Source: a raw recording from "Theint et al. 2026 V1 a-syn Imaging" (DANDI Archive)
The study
Thy1-jRGECO1a mice were injected in primary visual cortex (V1) with alpha-synuclein pre-formed fibrils, which seed aggregates like those of Lewy body dementias, or with a control solution. They were imaged awake through a cranial window over the following months to ask how this pathology affects spontaneous and visually evoked neuronal activity.

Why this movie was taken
It is one of many recordings in that series, not chosen for what it shows. Awake head-fixed mouse 329, 5 months after injection (fibrils or control not stated), upper layers of V1, 200 µm deep. Two-photon imaging of the red calcium indicator jRGECO1a, which brightens when neurons fire; it does not report aggregates. Left: fluorescence, fixed contrast. Right: same field, dF/F above each pixel's 30th percentile, black 0% to white +78%; faint flickering grain is photon noise. Gratings in one of 8 directions were shown to the opposite eye for 1 s, with 3 s gray between; onsets and directions are not in the file. Excerpt of 600 of 1500 raw frames (10 Hz), 4 averaged per frame: 150 frames, 0.4 s apart, 0 to 59.6 s. Pixels 1.1 µm. Rigidly aligned and smoothed; motion in depth remains, bleaching uncorrected; view may be rotated or mirrored.

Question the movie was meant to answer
Which neurons in this field change fluorescence during grating presentation, when, and how strongly?

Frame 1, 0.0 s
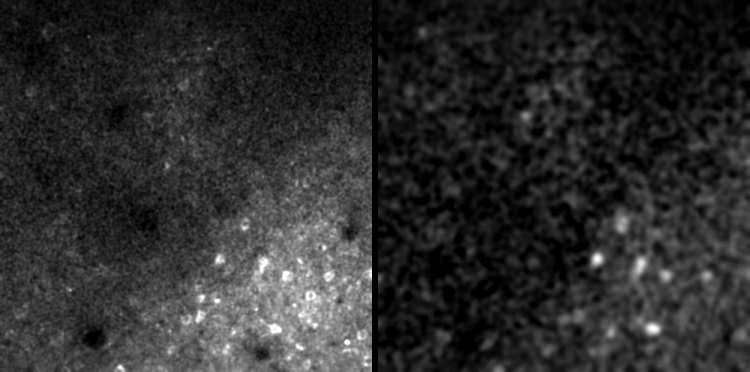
The tissue is layer 2/3 of visual cortex, where excitatory pyramidal neurons receive input from layer 4 and from one another, under the control of local inhibitory cells. In mouse V1 many of these neurons fire for a preferred grating direction or orientation, so each stimulus should recruit a different sparse subset, on top of activity tied to arousal and running. Spikes open voltage-gated calcium channels, and calcium binding brightens jRGECO1a, which rises quickly and fades over roughly a second. The study asks whether seeded alpha-synuclein, normally a presynaptic protein, disturbs this firing; aggregates are invisible here and this mouse's treatment is unknown.

The network is already sparsely active. About half a dozen somata stand above their own baselines, two of them strongly, while other labelled neurons beside them stay near baseline, so resting brightness alone does not mark firing. Many somata appear as rings because the indicator is largely kept out of the nucleus, and the round dark gaps are probably blood vessels. Clear somata cluster in one corner; elsewhere, weak expression or poor light collection could hide activity, so darkness there is not evidence of silence. The active cells may be answering a grating or firing spontaneously, and one frame cannot show whether their calcium is rising or decaying.

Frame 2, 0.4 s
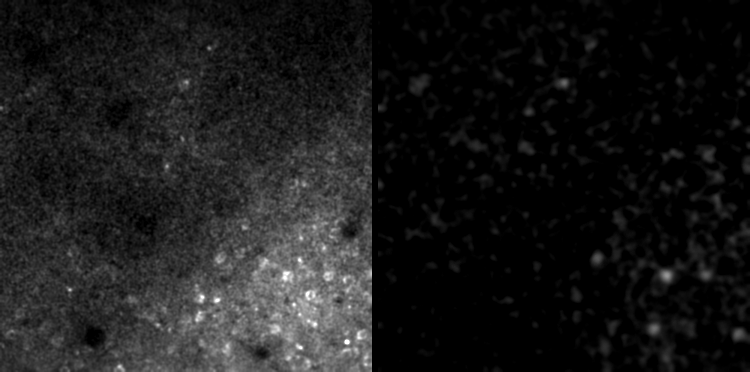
Calcium is falling in most of the neurons that were active at the start, which suggests their firing bursts have ended and pumps and exchangers are clearing the ion. The two strongest cells have lost about half of their dF/F, and the elongated one between them and the fainter one above have dropped into the background. In Thy1-jRGECO1a mice the signal halves in about 0.11 to 0.18 s after a grating response [PMC6181368], so losses this large within 0.4 s need no other cause. Two neighbouring somata keep a clear signal, so the cells are not fading in step. Those two probably fired later or are still spiking.

The diffuse signal between cells has also dropped by about a tenth across the field, including where few somata are visible. Compact bright structures keep their brightness, so a shift in depth or a change in illumination is not needed to explain it; quieting of the surrounding axons and dendrites is more likely, though one step cannot settle this. A grating ending would fit, but so would a spontaneous event.

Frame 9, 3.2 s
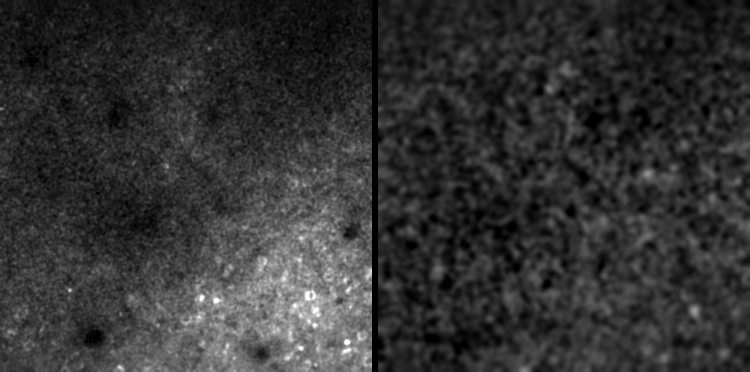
The population falls quiet by 0.8 s, then individual neurons fire one after another, with no clear volley that would mark a grating. The two somata that had kept their signal lose most of it, which suggests they were also decaying. At 1.2 s two neurons in the weakly fluorescent tissue rise; one is still raised at 1.6 s and gone by 2.0 s, about right for a brief burst cleared by pumps and exchangers. It confirms that the dim area contains responsive cells. At 2.0 s another soma there, near the field edge, fires strongly for a single 0.4 s step.

A soma in the brightly labelled corner then rises from 2.4 s to a strong peak at 2.8 s, probably a spike burst. It keeps under half of that at 3.2 s, the decay expected of jRGECO1a in these mice, which halves in under 0.2 s [PMC6181368]. Meanwhile diffuse signal climbs across the field, with a dip at 2.4 s, to its highest so far at 3.2 s. Labelled structures keep their brightness, so this rise is probably activity in axons and dendrites, driven by a stimulus or by arousal.

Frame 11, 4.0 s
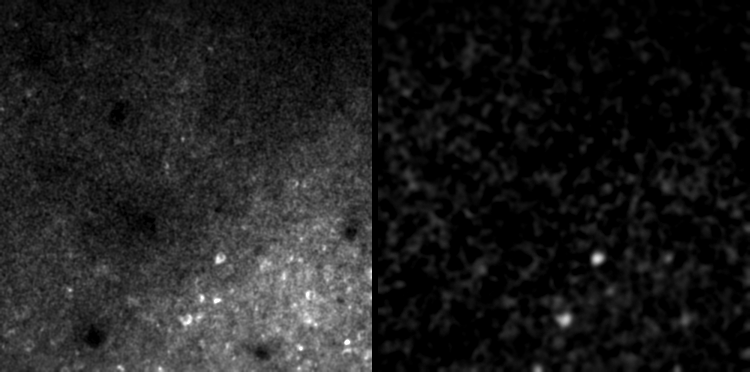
Several neurons near one another become active almost together, the first grouped recruitment since the opening activity. By 3.6 s, four somata at the margin of the brightly labelled region and one at the field edge stand above baseline. Two of the four then strengthen sharply by 4.0 s, to about 70% and 55% dF/F over their surroundings, so their calcium is probably still building from continued spiking, while the others fade, including the edge soma, which keeps a weaker signal. The upper of the two was also one of the strongest cells at 0.0 s. Most labelled neighbours stay near baseline, so recruitment remains sparse.

Diffuse signal drops across the whole field by 4.0 s, just as the two cells peak. Compact bright spots beside them do not change, which favours real firing over movement into focus, and suggests that the surrounding axons and dendrites were active shortly before these somata. Shared grating input would explain the near-simultaneous start and the 4 s return of the upper cell; so would a spontaneous event. Without stimulus times, only recurrence in later cycles could help separate them.

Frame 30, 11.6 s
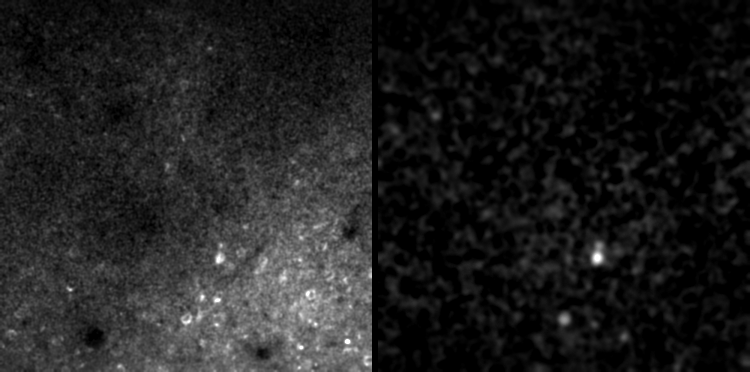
Different small groups of neurons take turns firing, and one pair recurs. The two somata that were strong at 4.0 s are silent by 4.4 s. Both are strongly raised again from 7.2 to 8.0 s, then lost by 8.8 s, and together once more at 11.2 and 11.6 s, the upper reaching about 85% dF/F. Spacing near 4 s matches the stimulus cycle, so this strengthens the case for shared grating input. Repeating in successive cycles would imply broad tuning, unless the directions repeated, and so few events cannot exclude spontaneous co-activity.

Around them, other cells take over: one beside the vessel at 6.4 s; one in the dim tissue at 8.0 s; one at the corner at 8.0 and 8.4 s, with a soma deeper in the bright region at 8.4 s; two weaker cells at 9.6 s; and another near the field edge at 10.4 s. This turnover fits sparse, cell-specific recruitment.

The pair nearly vanishes from the raw fluorescence when quiet, but two compact bright spots right beside it stay constant. Dim resting fluorescence with little calcium therefore explains the disappearance better than movement out of focus.

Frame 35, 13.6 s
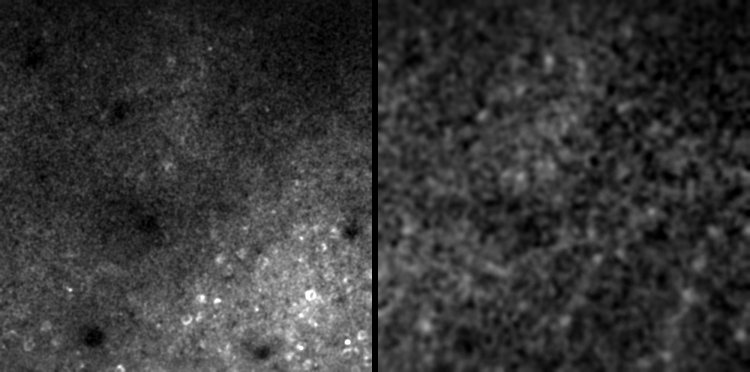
The recurring pair falls silent again, and no strong somatic burst replaces it. The upper cell drops from about 83% to 21% dF/F by 12.0 s and to under 10% by 12.4 s, and its partner fades with it. In Thy1-jRGECO1a mice the signal halves in under 0.2 s [PMC6181368], so this is the tail expected once spiking stops. The pair's roughly 4 s rhythm stands as evidence for grating input. One soma near the field edge is moderately raised at 12.0 s and lost by 12.4 s.

Diffuse signal then rises across the field at 12.8 s and further by 13.6 s. Vessel shadows look sharper because the tissue around them brightens while the unlabelled lumen changes less, and compact bright spots keep their brightness, so activity in axons and dendrites, driven by arousal or a stimulus, explains this better than a depth shift. A ringed soma in the bright corner is modestly raised at 13.2 s and weaker at 13.6 s, possibly brief firing but small. The pair itself begins a weak rise by 13.6 s.

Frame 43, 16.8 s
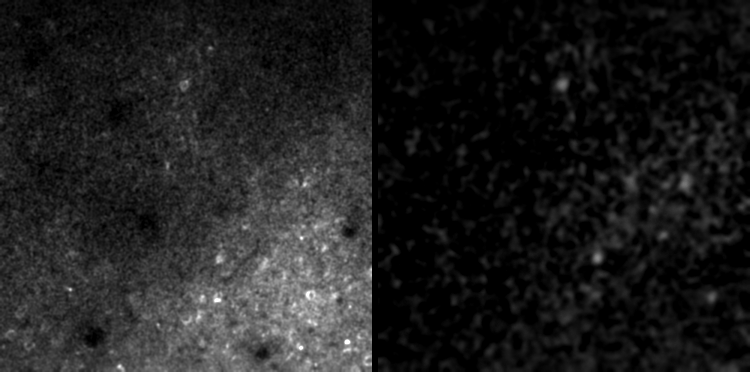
Firing passes through small groups of neurons and builds to the largest recruitment so far. At 14.0 s a soma beside the vessel in the bright region is strongly active, with two weaker cells nearer the corner and the recurring pair weakly raised. The vessel cell peaks at 14.4 s, is still strong at 14.8 s and is mostly gone by 15.2 s, when at least three somata in the dim tissue are raised, two strongly. The upper cell of the recurring pair, at the margin of the bright region, climbs from 15.2 s to about 108% dF/F at 16.0 s, then falls to 80% at 16.4 s and 38% at 16.8 s, a course that fits a spike burst followed by calcium clearance. At 16.0 s its lower partner and about five other somata are active too. One dim-tissue cell also peaks then and fades by 16.8 s.

Diffuse signal stays high from 13.6 to 15.2 s, then collapses by 15.6 s just as the margin soma strengthens, so that cell's rise is not spill-over. The elevation outlasts a 1 s grating, so arousal may add to activity in axons and dendrites; compact spots do not change. The pair's return about 4 s after 11.6 s again favours grating drive, though the earlier, staggered cells are not one shared onset response.

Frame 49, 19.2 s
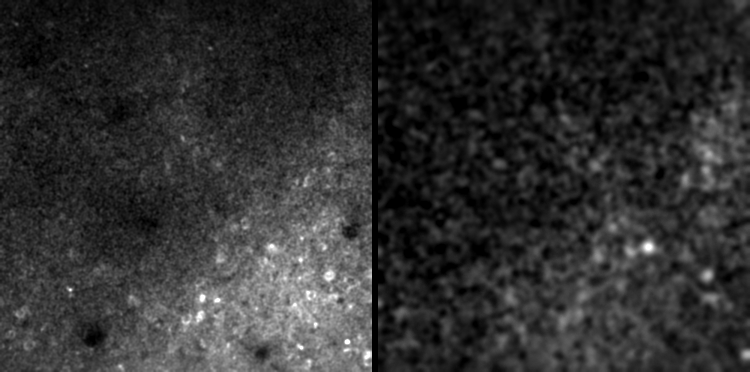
The network goes quiet after a brief recruitment, then a new group of neurons becomes active together. At 17.2 s a soma at the field edge fires strongly and a few others rise modestly with the diffuse signal; most are gone by 17.6 s, as expected of brief bursts reported by this fast indicator. Activity is lowest at 18.0 and 18.4 s, apart from two faint somata near a vessel in the dim tissue.

By 19.2 s one soma at the margin of the bright region is strongly active, with a weaker neighbour beside it and another soma deeper in that region, none clearly raised 0.4 s earlier. That abrupt onset fits spike bursts. The upper cell of the recurring pair, a different margin soma, is weakly raised as well. A patch of somata and surrounding processes near the field edge also brightens, suggesting local input. Groups at about 4, 8, 11.6, 16 and now 19.2 s keep the roughly 4 s spacing and favour grating drive, while the 17.2 s event falls between them and was probably spontaneous.

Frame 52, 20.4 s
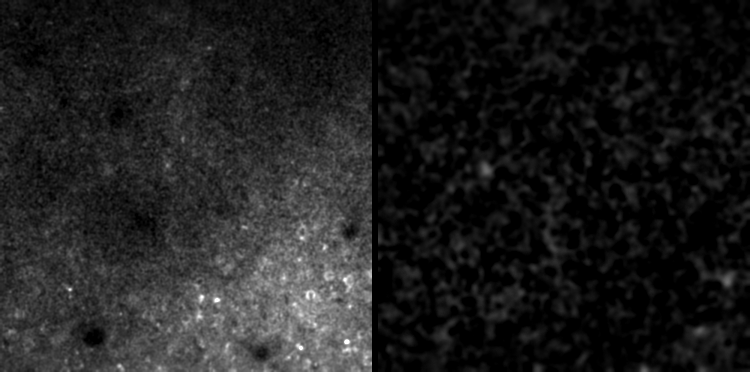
The grouped recruitment shifts from cell to cell, peaks and ends within about a second. The soma deeper in the bright region, moderately raised at 19.2 s, becomes intensely active at 19.6 s, reaching the top of the displayed dF/F scale, so continued spiking probably loaded it with calcium. About six somata join it more weakly, among them the recurring pair, whose upper cell reaches only about 40% dF/F, its weakest peak so far but again some 4 s after the last. The margin soma that led at 19.2 s is already lost. Diffuse signal falls as these cells brighten, so spill-over from their surroundings cannot explain the rises.

The strongest cell keeps about 70% of its peak at 20.0 s, slower than the indicator alone would decay, so some spiking probably continued; by 20.4 s it is near baseline. Most of its companions are faint by 20.0 s, within the normal decay. One dim-tissue soma stays weakly raised at 20.0 and 20.4 s. A shared grating response now fits better than a spontaneous event, with the strength and the partners differing between cycles.

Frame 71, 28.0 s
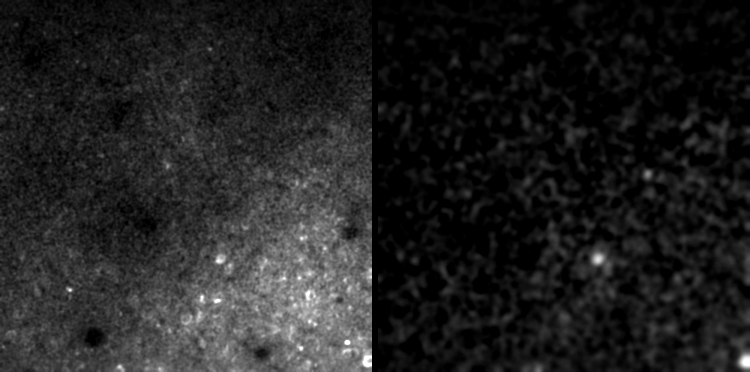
Excitation in the network stays sparse, but the upper cell of the recurring pair, at the margin of the bright region, fires from 23.2 to 24.0 s and again from 27.2 to 28.0 s, silent in between. Its partner joins weakly at 23.2 and 24.0 s but is barely raised near 28.0 s, when instead a soma at the corner edge becomes intensely active and another nearer the dim tissue rises weakly. A different soma of the bright region fires alone at 24.8 s.

With peaks near 0, 4, 7.6, 11.2, 16, 19.6, 24 and 27.6 s, this margin cell has fired in eight successive cycles of about 4 s. Chance spontaneous firing is now an unlikely account. If the grating direction changed from cycle to cycle, the cell must be broadly tuned or driven by something common to every presentation, such as contrast onset or offset, or arousal; the changing partners would fit narrower direction preferences.

Diffuse signal is high at 22.8 and 26.8 s and lower as this cell peaks, so spill-over does not explain it, and compact spots beside it stay constant, which favours real calcium entry. At 22.8 s two somata at the field edge are also raised, earlier in the cycle than this cell.

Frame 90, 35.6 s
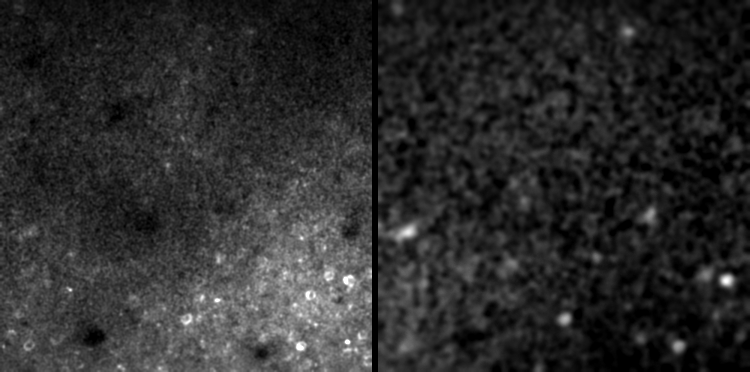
Small groups of neurons continue to be recruited with quiet spells between them, and the margin soma fires in its ninth successive cycle, this time with the largest group so far. After its 28.0 s burst it is gone by 28.8 s, while a soma at the corner stays raised to 29.2 s. One cell fires at 29.6 s, and just one dim-tissue cell is faintly active at 30.4 s. From 31.2 to 32.0 s about eight or more somata fire within a second: the margin soma, its partner, a cell beside the vessel and one in the dim tissue lead at 31.2 s, and others reach their peak at 31.6 or 32.0 s. The margin soma passes 100% dF/F at 31.6 s, is still near 60% at 32.8 s and is silent by 33.2 s with the rest. The staggered order would fit cells with different latencies or phase preferences within one grating response.

A new mixture is active at 35.2 and 35.6 s. One soma deep in the bright region has grown from a weak signal at 34.4 s, the margin soma's partner returns strongly, one 32.0 s cell returns faintly, and others join, including a patch at the field edge. The margin soma is only beginning to rise at 35.6 s. Diffuse signal is high again while compact spots are unchanged, so axons and dendrites are probably active too.

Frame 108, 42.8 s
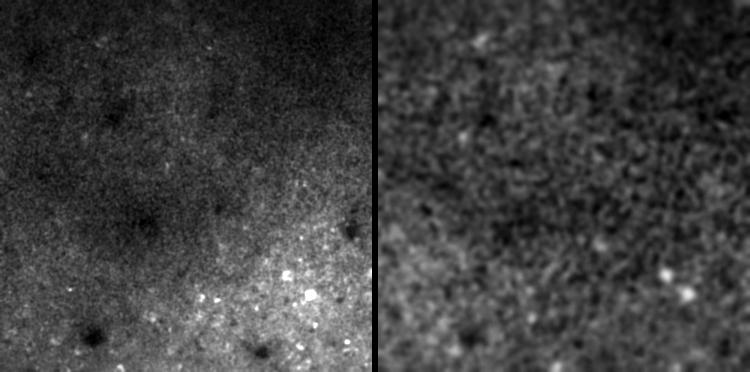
Firing continues to turn over, and the margin soma with its partner keeps returning once per cycle. At 36.0 s the margin soma reaches about 90% dF/F, its partner weaker. The soma deep in the bright region, strong at 35.6 s, dips at 36.0 s and is strong again at 36.4 and 36.8 s, so it probably fired two bursts; it fades from 37.2 s as its calcium clears.

Somatic activity is sparse at 38.0 and 39.2 s, but between them, at 38.4 s, two neighbouring somata in dim tissue near the field edge reach the top of the dF/F scale while diffuse signal is high. At 39.6 s the margin soma, its partner and a soma at the field edge fire together, on the 4 s rhythm, which further supports grating drive. At 40.4 s only weaker cells are raised, but another soma cut by the field edge then stays active from about 41.2 to 42.4 s.

At 42.8 s two adjacent somata in the bright region are strongly active, about a second before the margin soma would be due, so they may answer an earlier phase of the same cycle. The lower one, usually a ring, appears filled in, as it did at 38.4 s; its resting fluorescence already nears the display ceiling, so added calcium signal is enough to close the ring. Diffuse signal also rises broadly without a change in compact spots.

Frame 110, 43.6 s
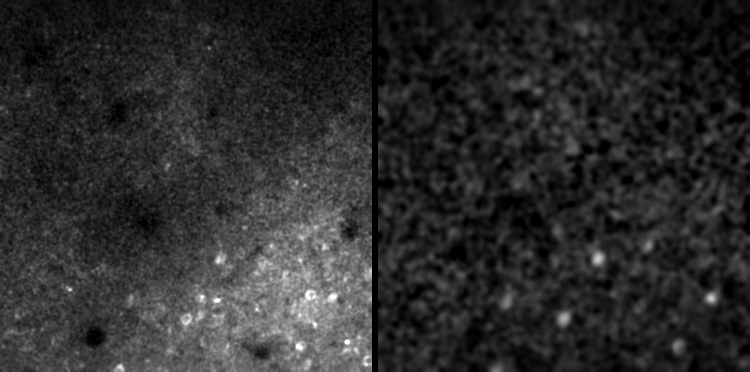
The active group turns over again, ending with the pair that has marked each cycle. Of the two 42.8 s somata, the lower loses its signal by 43.2 s and the upper by 43.6 s. At 43.2 s the margin soma's lower partner becomes strongly active, with the margin soma itself just rising; by 43.6 s the margin soma is strong and the partner is beginning to fade. Two cells deeper in the bright region and a weaker one at the edge of the dim tissue are also raised. The partner thus leads by one step here, and the timing again falls on the 4 s rhythm, further support for grating drive.

Diffuse signal falls throughout, so spill-over cannot explain these rises; its peak about a second before the margin soma suggests that surrounding axons and dendrites are engaged earlier in the cycle. The partner's ring appears where none was clear because its resting fluorescence is dim and calcium makes it visible, and the lower 42.8 s cell regains its ring as its signal drops below the display ceiling. Compact spots nearby do not change, so a depth shift is not needed for this exchange of active cells.

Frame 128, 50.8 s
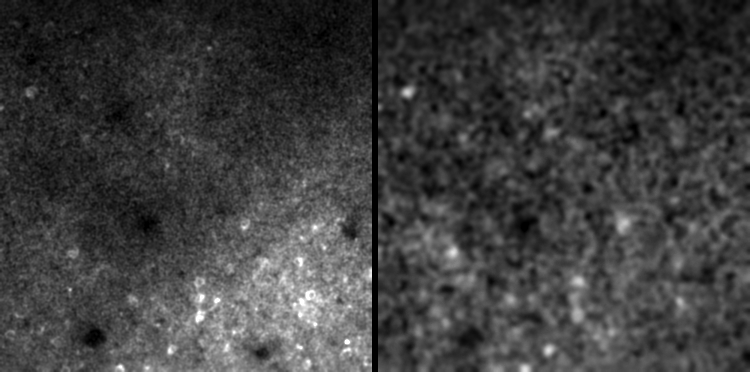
The network stays sparse after the 43.6 s group. The margin soma is still raised at 44.0 s with a cell at the edge of the dim tissue, and one soma cut by the field edge stays active from 44.0 s, declining only slowly after 47 s, which in a fast indicator means continued spiking. A second soma of the margin then fires intensely, rising from 46.8 s to the top of the displayed scale at 47.6 s and decaying through 48.0 s to near baseline at 48.4 s. Its location keeps a compact bright spot in raw fluorescence before and after, neighbouring structures stay put and diffuse signal is low, so this is among the clearest evidence for real calcium entry and clearance.

At 48.0 s the cycle's usual margin soma fires too, with a cell near the corner and one in the dim tissue, 4 s after its last burst; its lower partner is silent. The 4 s rhythm therefore holds.

A dim-tissue soma, weakly raised at 49.6 s, strengthens by 50.8 s, when several others join across the field and diffuse signal rises broadly. No somata there need to move into focus for this: the rise comes about a second before the margin soma is next due, as in several earlier cycles, and probably reflects activity in axons and dendrites.

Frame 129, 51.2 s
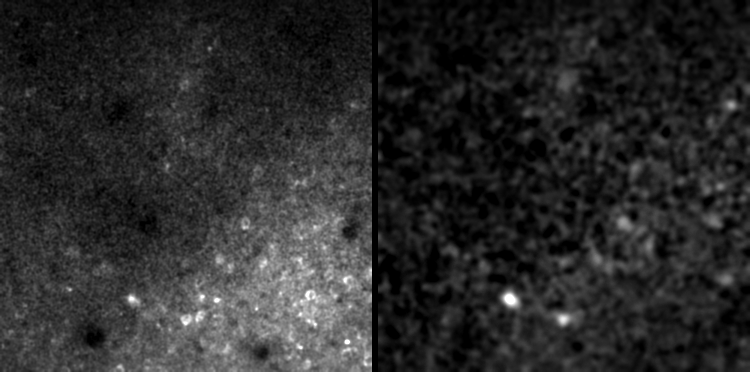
Firing passes from the scattered 50.8 s group to one intensely active neuron at the dim edge of the bright region. Its soma, already at about 35% dF/F 0.4 s earlier, now reaches about 100%, the top of the displayed scale, so a spike burst probably loaded it with calcium. Diffuse signal falls as it rises, ruling out spill-over. A second strongly raised soma nearby is the margin soma's lower partner, which was silent in the previous cycle; its ring was not clear before because its resting fluorescence is dim. The margin soma itself is starting to rise, about 4 s after its 48.0 s burst, so the cycle continues on time. One soma in the bright region stays modestly raised.

The dim-tissue soma and the field-edge soma lose their dF/F in the same step. In Thy1-jRGECO1a mice the signal halves in under 0.2 s [PMC6181368], so a pause in spiking is enough to produce such a drop within 0.4 s, and the field-edge cell's long signal was probably sustained firing. Different cells joining the pair in successive cycles would fit a changing grating direction.

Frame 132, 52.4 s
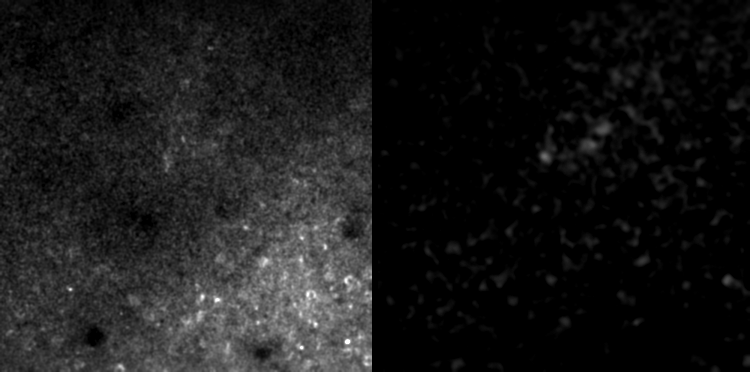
The 51.2 s burst ends in steps, while two more neurons peak in turn before the network falls quiet. The strongest soma drops to roughly half its signal at 51.6 s and a fifth at 52.0 s, a graded fall that fits calcium clearance as spiking stops. The lower partner stays strong at 51.6 s and is faint by 52.0 s, its ring fading because the cell is dim at rest. The margin soma, already rising at 51.2 s, peaks at 51.6 s at about 50% dF/F, again about 4 s after its last burst, and another soma deeper in the bright region rises at 52.0 s as the first fades. One soma nearer the corner holds a modest signal throughout.

By 52.4 s only a few weak somata remain, mostly in the dim tissue, and diffuse signal is low apart from a slight rise at 52.0 s. The sequence lasts about 1 s and falls on the same 4 s beat as the margin soma's earlier bursts, so one grating probably drove cells with different latencies or phase preferences, although which cells it drove cannot be read without the stimulus times.

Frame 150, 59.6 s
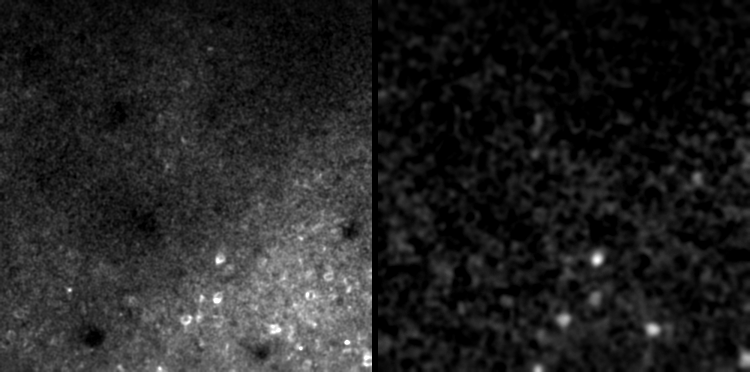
The network stays sparse, with single neurons and small groups firing in turn, and ends with the recruitment of about six somata. At 54.4 s one soma at the dim edge of the bright region fires strongly alone, and at 55.2 s one at the upper margin. The margin soma that marks each cycle is raised from 55.2 to 56.0 s, peaking at 55.6 s near 60% dF/F with its lower partner weaker. At 56.8 and 57.2 s a soma beside the vessel is strongly active, joined at 57.2 s by a pair in the dim tissue; all three are near baseline by 58.4 s.

At 59.6 s the margin soma returns strongly, with its partner, a soma deeper in the bright region, one at the field edge and one at the corner, all of which have fired with it before. It has now fired about every 4 s, sixteen times without a miss, which strengthens the case for grating drive or something locked to it, such as arousal; the 57.2 s group falls between the beats and was probably spontaneous.

Several rings become clear at 59.6 s because dim cells have filled with calcium signal; compact spots are unchanged. Recording ends before their decay, and the treatment remains unknown, so none of this activity can be attributed to alpha-synuclein.

